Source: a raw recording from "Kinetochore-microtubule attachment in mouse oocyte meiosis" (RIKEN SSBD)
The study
The authors ask how the stability of attachments between kinetochores (the chromosomes' attachment sites) and microtubules is regulated during meiosis I in mouse oocytes, including the roles of kinases and of the phosphatase PP2A.

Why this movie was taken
It is one of several recordings of oocytes expressing a tagged PP2A regulatory subunit; others in the set show B55 or PR72. Here the subunit is B55 (by the folder name), fused to three mEGFPs. No drug or other treatment is stated. Left panel: confocal fluorescence, a maximum projection of 17 planes 1.5 µm apart, so depth is lost; green is the B55 fusion, magenta is H2B-mCherry (chromosomes). Right panel: transmitted light, middle plane only. The field is 30 µm wide, so only part of the oocyte may be in view. There are 57 frames about 15 min apart, from 0 to 839.2 min; one is missing and black. The stage at the first frame is not recorded. Jumps of the whole field are probably microscope re-centring. Images are smoothed, gamma 0.8, with fixed contrast per channel, so a weak channel can show mostly background; bleaching is uncorrected.

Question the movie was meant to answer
Where is the B55 fusion relative to the chromosomes, and does this change over time?

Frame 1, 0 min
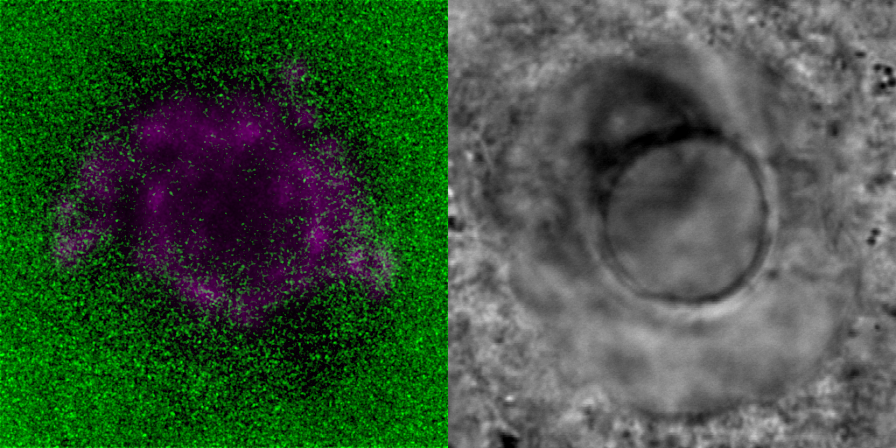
This is a fully grown mouse oocyte still arrested in prophase I, with its germinal vesicle (nucleus) intact: in transmitted light, a smooth nucleus over 20 µm wide stands out from granular cytoplasm and holds a large, round nucleolus. H2B-mCherry shows chromatin as diffuse patches, many gathered around the nucleolus and others towards the nuclear edge, so the homologous chromosome pairs have not yet condensed into compact bivalents.

The B55 fusion is mostly cytoplasmic and largely kept out of the nucleus; the speckle over the chromatin is probably noise plus cytoplasm above and below, since the projection removes depth. The nuclear envelope therefore still separates most of this PP2A subunit from the chromosomes.

In mouse oocytes generally, rising Cdk1 activity breaks down the envelope, chromosomes condense, and microtubules build a spindle without centrosomes. Kinetochores then make attachments that are often wrong at first; Aurora kinases destabilise them, while phosphatases, including PP2A bound to B56 subunits, help stabilise them. Regulatory subunits direct PP2A to particular places and substrates, and B55 is best known for reversing Cdk1 phosphorylation at mitotic exit. The movie can test whether B55 gathers on chromosomes or kinetochores once the barrier is gone, or stays diffuse.

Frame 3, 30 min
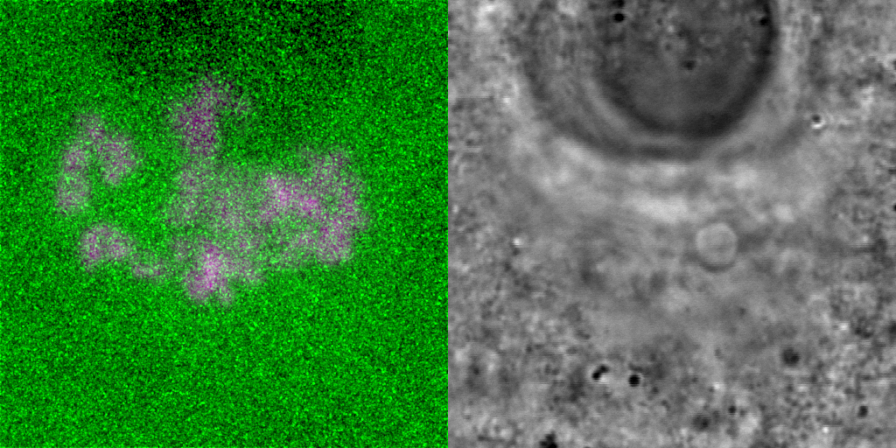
The oocyte has resumed meiosis: its nuclear envelope has lost its barrier, most likely between 15 and 30 min, because the nucleus and its large nucleolus were still outlined at 15 min and neither is by 30 min. Cdk1 probably drove this by phosphorylating lamins and nuclear pore proteins. The nucleolus has largely dispersed; a small sphere about 3 µm wide may be its remnant or a vesicle. Much of the former nucleus is still a smooth, granule-poor zone, so organelles have not moved in among the chromosomes.

Chromatin has left its ring around the nucleolus and gathered into separate clumps, consistent with condensing bivalents, though individual ones are not resolved.

The B55 fusion now fills the former nuclear region, and is about a tenth brighter there than in the granular cytoplasm around it. Its signal inside the nucleus had already risen by 15 min, so the envelope may have begun to leak before it visibly broke down, although a change of focus could add to this. The fusion remains diffuse, without enrichment on chromatin or kinetochore-like dots, so access alone has not recruited it there. The large dark body beside the chromosomes, where B55 is weaker, was already touching the nucleolus earlier and may be an oil droplet from injection.

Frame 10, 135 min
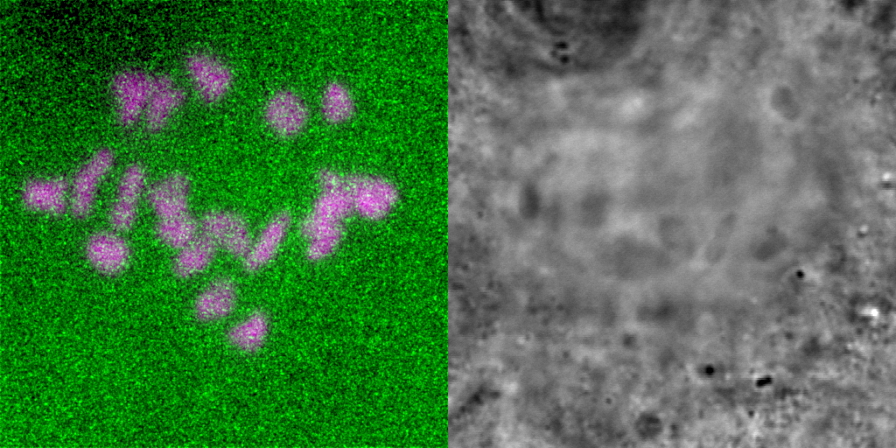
The oocyte has condensed its chromatin into separate bivalents and is now in early prometaphase I. The H2B-mCherry clumps were still merged at 45 min, began separating by 60 min and were mostly discrete by 90 min; at 135 min roughly 20 bodies can be distinguished, matching the 20 bivalents of a mouse oocyte. Condensin probably drives this compaction.

The bivalents have also spread from about 20 to 25 µm across, without forming a belt or plate. In other mouse oocytes, a growing ball of microtubules pushes chromosomes outward before the spindle becomes bipolar; that is probably happening here, but microtubules are unlabelled. Several bivalents are rod-like at 135 min, which could reflect early pulling or simply viewing angle.

The bivalents stay within a smooth, granule-poor zone. At 60 min a thin, wrinkled outline, probably envelope remnants, still bounded it; by 90 min that outline is no longer visible.

The B55 fusion remains diffuse, with no visible enrichment on the individualised bivalents.

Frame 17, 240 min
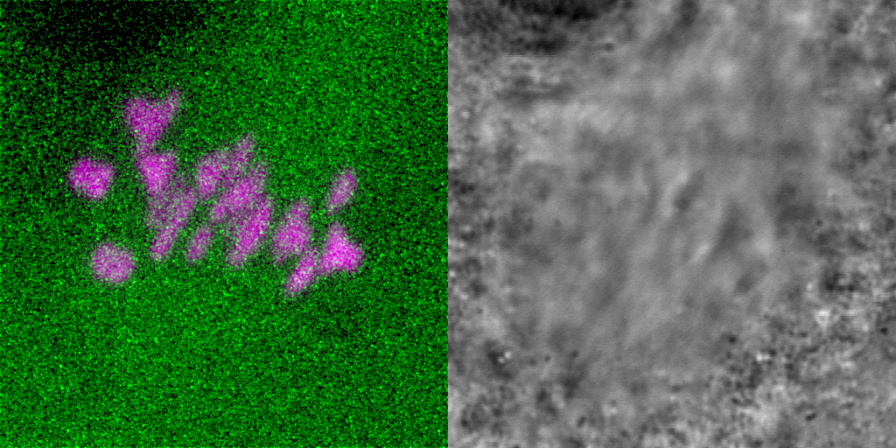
The oocyte is gathering its bivalents towards a metaphase plate, probably on a newly bipolar spindle. At 150 min the bivalents were still scattered. By 165 to 180 min several central rods pointed the same way, and by 210 min most bivalents had joined an oblique band about 20 µm long. The rods lie roughly across this band, as expected if microtubules pull the two homologues of each bivalent towards opposite poles. Transmitted light supports this: from about 210 min, streaks parallel to the rods cross the granule-free zone, probably spindle fibres, with organelles excluded around them.

Alignment is incomplete. At 240 min two bivalents sit off one side of the band and a smaller one off the other. One of the first two touched the band's end cluster at 225 min and then separated, so positions remain unsettled; error correction could explain this, but attachments are not visible.

The B55 fusion stays diffuse, with no visible kinetochore-like dots as bivalents congress. B55 thus shows no detectable recruitment accompanying this step.

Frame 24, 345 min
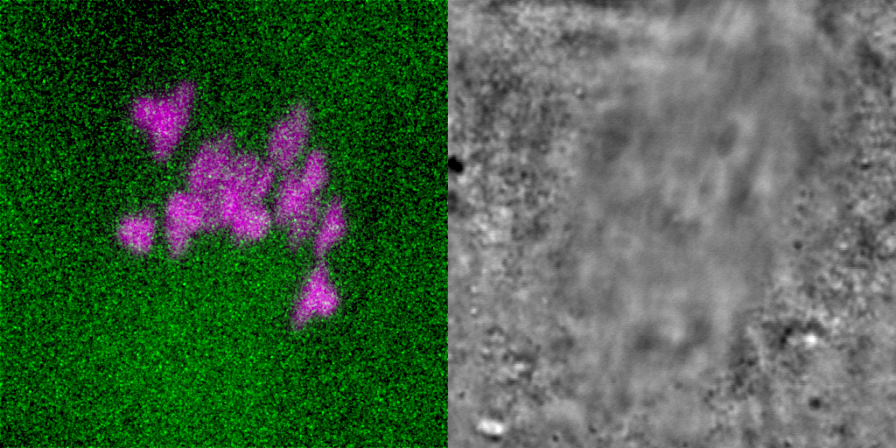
The oocyte is still in prometaphase I: its main group of bivalents packs closer together, but stragglers keep leaving and approaching it. The group shortens from about 20 to 12 µm, and its central rods now overlap, still roughly parallel. The granule-free zone around them narrows by about 5 µm, so the spindle is probably slimming and lengthening into a barrel.

One compact, triangular body at the plate's edge separated between 255 and 270 min, sat about 6 µm poleward through 330 min, then met the plate's edge again by 345 min. A rounded bivalent at the other end of the band, but toward the same pole, touched the band at 300 min, was clear of it at 315 min and was closer again by 330 min. Several bodies also came off the band toward the opposite pole by 255 min, and a compact pair is still there at 345 min. These reversals suggest attachments being released and remade, as in Aurora-dependent error correction, though neither attachments nor kinase activity is visible.

No homologues have separated. The B55 fusion makes no chromosomal dots, even on misaligned bivalents, and is slightly weaker over the bivalents than beside them. It is no longer even in the cytoplasm: the half of the spindle zone away from the oil droplet grows to about 1.4 times as bright as the cytoplasm on either side. B55 may be collecting around that spindle half, or the droplet may be dimming the other half.

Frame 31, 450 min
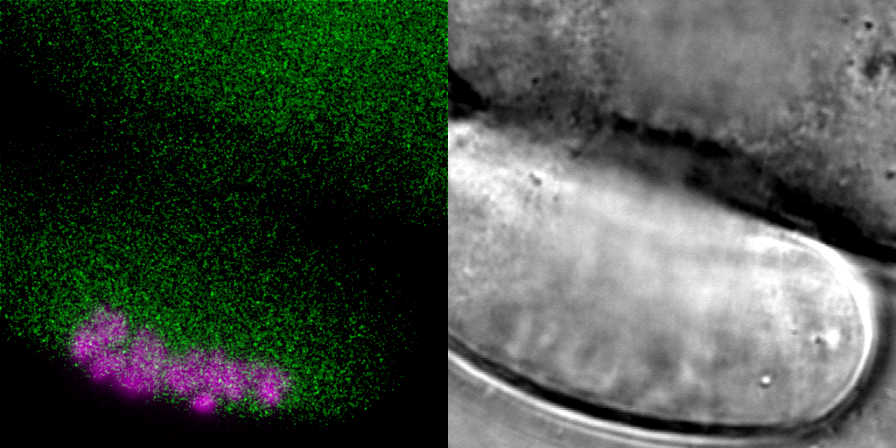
The oocyte has completed anaphase I segregation and pushed one chromosome set into its first polar body. The last stragglers joined the plate in steps: the triangular body was at its edge by 360 min, the rounded one stayed just off its flank until about 405 min, and another bivalent then sat just off the opposite side; by 420 min all were in one group. By 435 min the homologues had split into two sets about 17 µm apart, with no chromosome left between them. This abrupt release fits APC/C activation and separase cleaving arm cohesin, though neither is visible.

A corner of the cell edge is in view from 405 min, so the spindle was probably nearing the cortex. By 450 min a deep cleft separates the oocyte from a large polar body, whose chromosomes lie against its outer membrane; the oocyte's set is out of view. Abscission cannot be judged.

The B55 fusion makes no dots on either set as they part. Its brighter patch at the spindle half nearer the cortex strengthens to about 1.5 to 1.7 times the neighbouring cytoplasm by 405 to 435 min, so the contrast was in place before anaphase and was not created by it. Known Greatwall–ENSA inhibition controls PP2A-B55 activity without requiring relocation, so these images cannot say whether the phosphatase is activated at anaphase.

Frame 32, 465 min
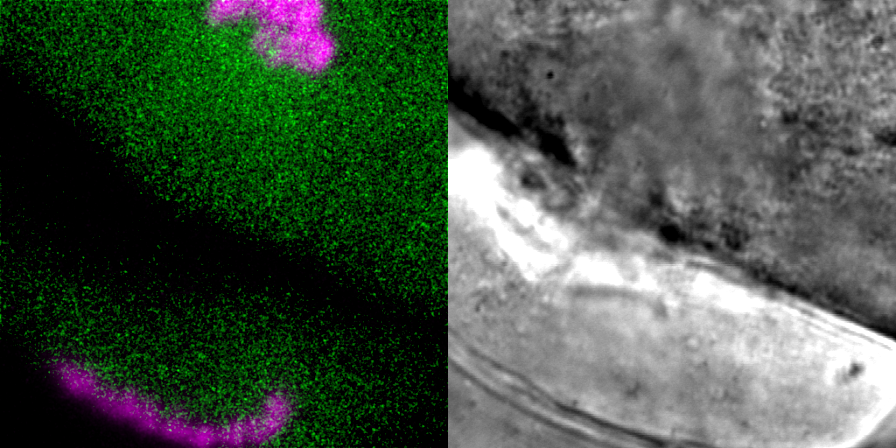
The oocyte and its polar body are now in late telophase I, with their chromosome sets well apart. The set kept by the oocyte is partly back in view as a lumpy, still-condensed mass, and the sets lie at least 27 µm apart, compared with 17 µm at 435 min. Anaphase spindle elongation and the polar body's outward bulging probably both contributed.

In the polar body, the separate clumps of 450 min have merged into a smooth, curved sheet against the outer membrane. The chromosomes are probably packing together there, although a changed viewing angle could exaggerate the flattening. A streaky patch interrupts the cleft between the cells, possibly the midbody bridge, so abscission remains uncertain.

The B55 fusion still makes no dots or rim on either set. Its brightest cytoplasm is close to the oocyte's chromosomes, at the start of the smooth, granule-poor zone leading to the cleft, nearly twice as bright as the cytoplasm to either side. A similar patch marked the spindle before anaphase, so it appears to follow the spindle region. Exclusion of organelles could raise it there; spindle association is possible but unproven.

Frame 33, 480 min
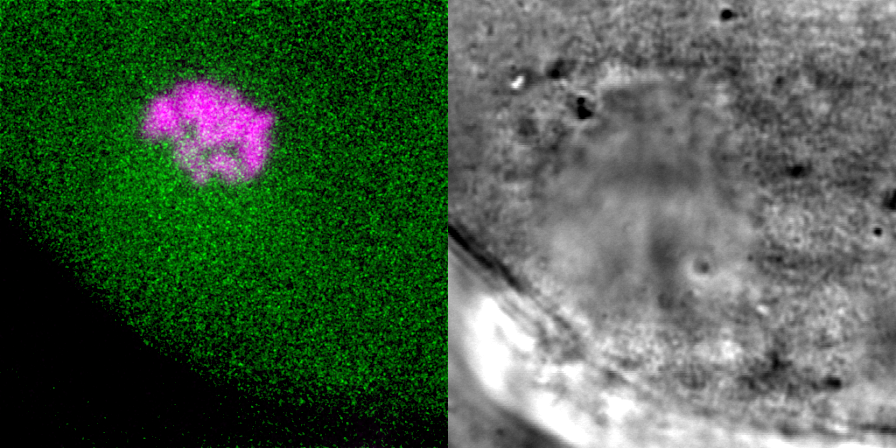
The oocyte is still in telophase I and holds its retained chromosomes in one compact mass about 12 µm inside the cortex, much as at 465 min. Re-centring now shows the whole set: a lumpy, C-shaped cluster about 9 µm wide, with a fainter centre facing the cleft. The chromosomes may form a ring or cup around the spindle end, though projection hides the true shape. They stay condensed and no nuclear outline has appeared, which fits the usual mouse oocyte pattern of entering meiosis II without rebuilding a nucleus. That step needs the Greatwall kinase Mastl: without it, PP2A activity is too high after meiosis I and a nucleus re-forms (PMC4662447).

The granule-free zone still reaches from the chromosomes towards the cleft, probably marking remaining spindle microtubules. A streaky patch persists at the oocyte's edge, possibly the midbody, but the polar body is largely out of view, so abscission stays unresolved.

The B55 patch persists in this zone, next to the chromosomes and about twice as bright as the cytoplasm to either side, too strong and lasting for noise. The droplet is out of view, so its shadow is a less likely cause here; organelle exclusion could still explain it. The chromosomes show no B55 dots or rim.

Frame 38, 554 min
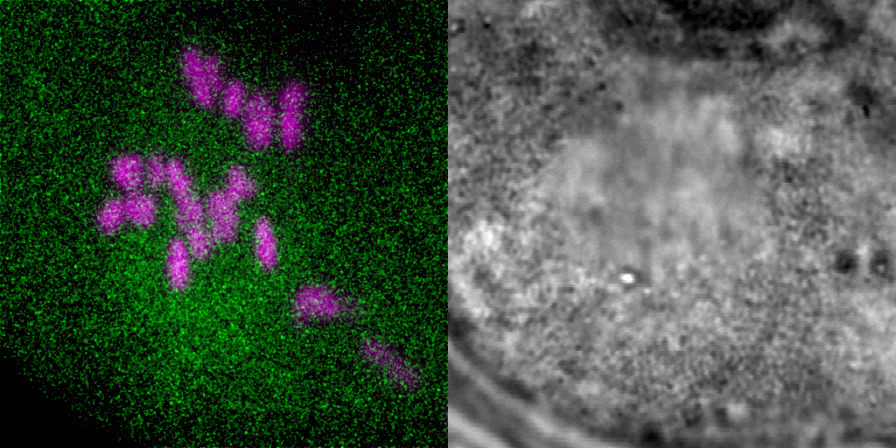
The oocyte has gone straight into prometaphase II, splitting its retained chromosome mass into individual chromosomes without a visible nuclear stage. The mass stays ring-like and loosens only from about 9 to 10.5 µm through 510 min, then breaks up: by 524 min clumps spread over about 13 µm, and by 539 min separate short rods span about 15 µm. The rods are probably dyads (sister chromatids joined at their centromeres), and rising Cdk1 activity and new microtubule forces could drive the release, though neither is visible.

By 554 min the dyads span about 16.5 µm in two groups, with no plate. Several rods are parallel and match faint streaks in the smooth zone, suggesting that a spindle is forming. Two fainter bodies off to one side could be outlying dyads or polar-body chromatin; similar material entered view at 539 min.

The B55 fusion makes no dots on the dyads. Its stronger patch now extends beyond the smooth zone seen in the middle plane, so organelle exclusion explains it less well, though projection limits this comparison.

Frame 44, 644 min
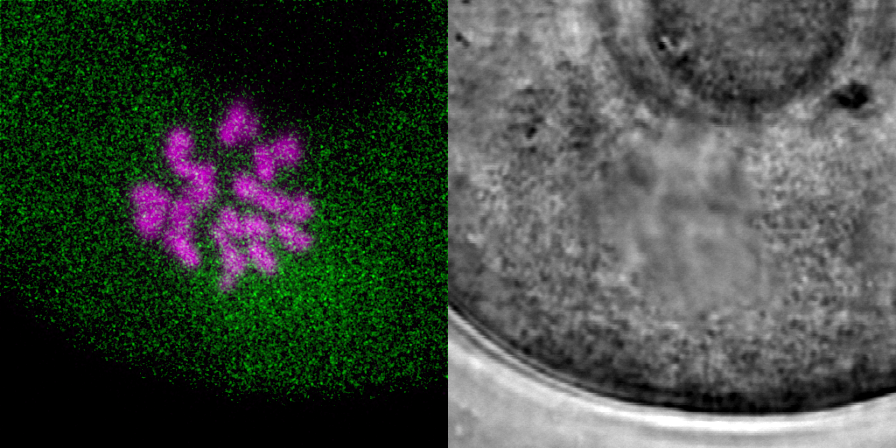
The oocyte is still gathering its dyads, probably in prometaphase II moving towards metaphase II. The two groups seen at 554 min are gone by 569 min, when the dyads are spread evenly over about 17 µm; by 584 min they have drawn into a cluster about 14 µm across. They then keep rearranging at a nearly constant spread of 12 to 14 µm, so gathering gives way to local movement. Microtubule capture and chromosome-arm motors probably drive both phases, though rotation of the oocyte could contribute to the brief splitting and spread.

By 644 min the dyads form a loose rosette of rods rather than a band. It could be a plate seen obliquely or nearly end-on: parallel streaks in the granule-free zone, visible to about 599 min, become less distinct. Unfinished congression could also explain it. No sister chromatids visibly separate.

The fainter outlying bodies, three of them at 569 min, are out of view by 584 min and were not seen joining the cluster, which favours polar-body chromatin without proving it.

B55 makes no dots on the dyads. Its stronger patch, about twice the neighbouring cytoplasm, persists on the cortical side, overlapping the cortical half of the granule-free zone and extending a little beyond it. The oil droplet, back in view on the other side of the dyads, carries almost no B55 and may dim the other half, making the patch look one-sided.

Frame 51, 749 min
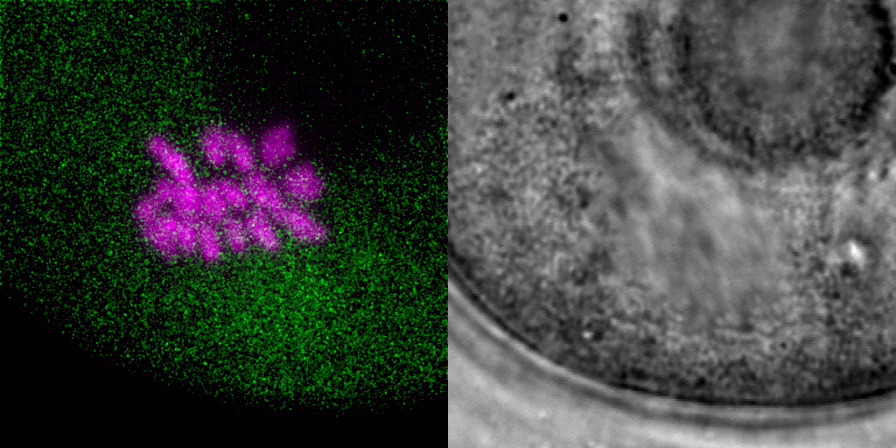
The oocyte keeps its dyads in a loosely organised metaphase II-like group, with no visible sister separation. They rearrange within a roughly 13 µm disc through 689 min, when about 18 to 20 bodies can be distinguished, close to the 20 dyads expected. By 734 min the group is slightly shorter, and between 734 and 749 min it narrows more quickly to about 9 µm along one axis while staying about 13 µm along the other. Streaks also become clearer in the granule-free zone, parallel to several rods. Probably the spindle is tilting, so an end-on plate is now seen obliquely; late congression could also contribute. In mouse oocytes, Emi2 restrains APC/C to hold this stage until fertilisation.

The B55 fusion still forms no dots, and its stronger patch remains towards the cortex. Dyads overlapping the probable oil droplet carry almost no B55 speckle, supporting a cytoplasmic source for speckle on the others, though the droplet may dim fluorescence.

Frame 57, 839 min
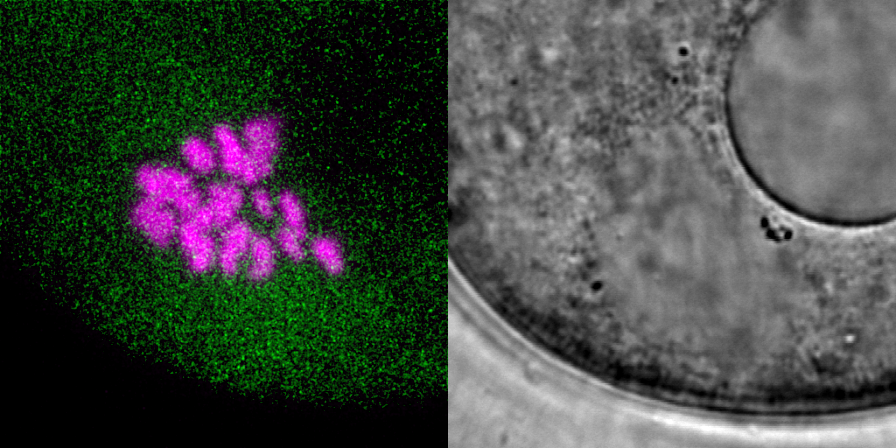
The oocyte remains in a metaphase II-like state, without separating sister chromatids or forming a stable, tight plate. The narrowing at 749 min did not last: the dyads span about 11 µm at 764 min, 9 µm at 779 min and 12 µm at 794 min along that axis, so it is weak evidence for late congression. A rocking spindle, dyads shifting within it, or both could explain this; the streaks fade again. One dyad at the group's edge lies clear of its neighbours by 839 min, so alignment is still loose. The continued arrest fits Emi2 restraining APC/C, though neither is visible.

The probable oil droplet now has a sharp, smooth outline, supporting that identity.

The B55 fusion stays diffuse and stronger towards the cortex. Over the whole movie it is first kept out of the nucleus, then mixes around the chromosomes, with no detectable kinetochore enrichment in either meiotic division. A weak or brief pool could be lost in this noise.

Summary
The oocyte completes meiosis I and enters meiosis II, changing its chromosomes from an enclosed, diffuse state into bodies a spindle can move. Between 15 and 30 min its nuclear envelope breaks down, probably through rising Cdk1 activity, and the B55 fusion, previously mostly excluded, mixes around the chromosomes. Bivalents become separate by about 90 to 135 min and form a band by 210 min, probably on a newly bipolar spindle. Stragglers approach and leave this band until about 420 min, consistent with error correction. Homologues have separated by 435 min, as expected if separase cleaves arm cohesin, and one set is in a large polar body by 450 min.

The retained set stays condensed without a visible nucleus, then breaks into dyads between 510 and 539 min. These spread to about 17 µm, regroup by 584 min and remain in a loose metaphase II-like group to 839 min. No sister separation is seen, consistent with known Emi2-dependent arrest. Microtubules, kinases and attachments are unlabelled, so these mechanisms are inferred.

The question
The movie answers this partly. At 0 min, the B55 fusion is mainly cytoplasmic and largely outside the nucleus. From 30 min it surrounds the chromosomes without visible dots or enrichment on them: 240 min shows this on congressing and misaligned bivalents, 465 min on segregated sets, and 554 and 839 min on dyads. In meiosis I it is slightly weaker over chromosomes than beside them. Its access to chromosomes therefore changes, but it shows no detectable recruitment to them. What does change is the cytoplasm: from about 285 min a brighter B55 region builds up beside the chromosomes, in the half of the spindle zone nearer the cortex.

An antibody study also found B55α spread through the mouse oocyte after envelope breakdown, but mainly nuclear before it (PMC5432312), unlike this fusion.

Noise, maximum projection, 15 min sampling and possible bleaching could hide weak or brief pools. A small spot doubling the local signal would usually have stood out until about 300 min, but could often be missed later. No kinetochore marker is present, and only one oocyte is shown. Localisation also cannot report phosphatase activity, and this movie alone cannot compare B55 with other subunits.

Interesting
1. The last stragglers repeatedly approach and leave the plate from 255 to 420 min, and homologues separate by 435 min. Anaphase may wait for final attachments, although the mouse oocyte checkpoint is known to tolerate some misalignment. I am confident of the movements, but not of the causal link. Kinetochore and Mad2 markers, faster imaging and Mps1 inhibition in many oocytes would test it.

2. The B55 fusion becomes stronger between the chromosomes and the cortex, rising from about 1.2 times the neighbouring cytoplasm at 285 min to 1.7 times at 405 min, and about twice in meiosis II. It could weakly associate with the spindle, fill the space organelles leave, or look one-sided because the oil droplet dims the other side. In a sister B55 oocyte the signal is also higher over the chromosome zone but more centred there, whereas in a PR72 oocyte the spindle zone is darker than its surroundings. The pattern is clear, but its meaning is uncertain. Single planes, droplet-free oocytes, free 3×mEGFP and nocodazole would help separate these explanations.

3. The retained chromosomes stay packed for over 45 min, then scatter between 510 and 539 min. Loss of chromosome cohesiveness or new spindle forces could cause this. The release is clear, its cause speculative. Imaging Ki-67 and microtubules, with Ki-67 depletion or nocodazole, would distinguish them.

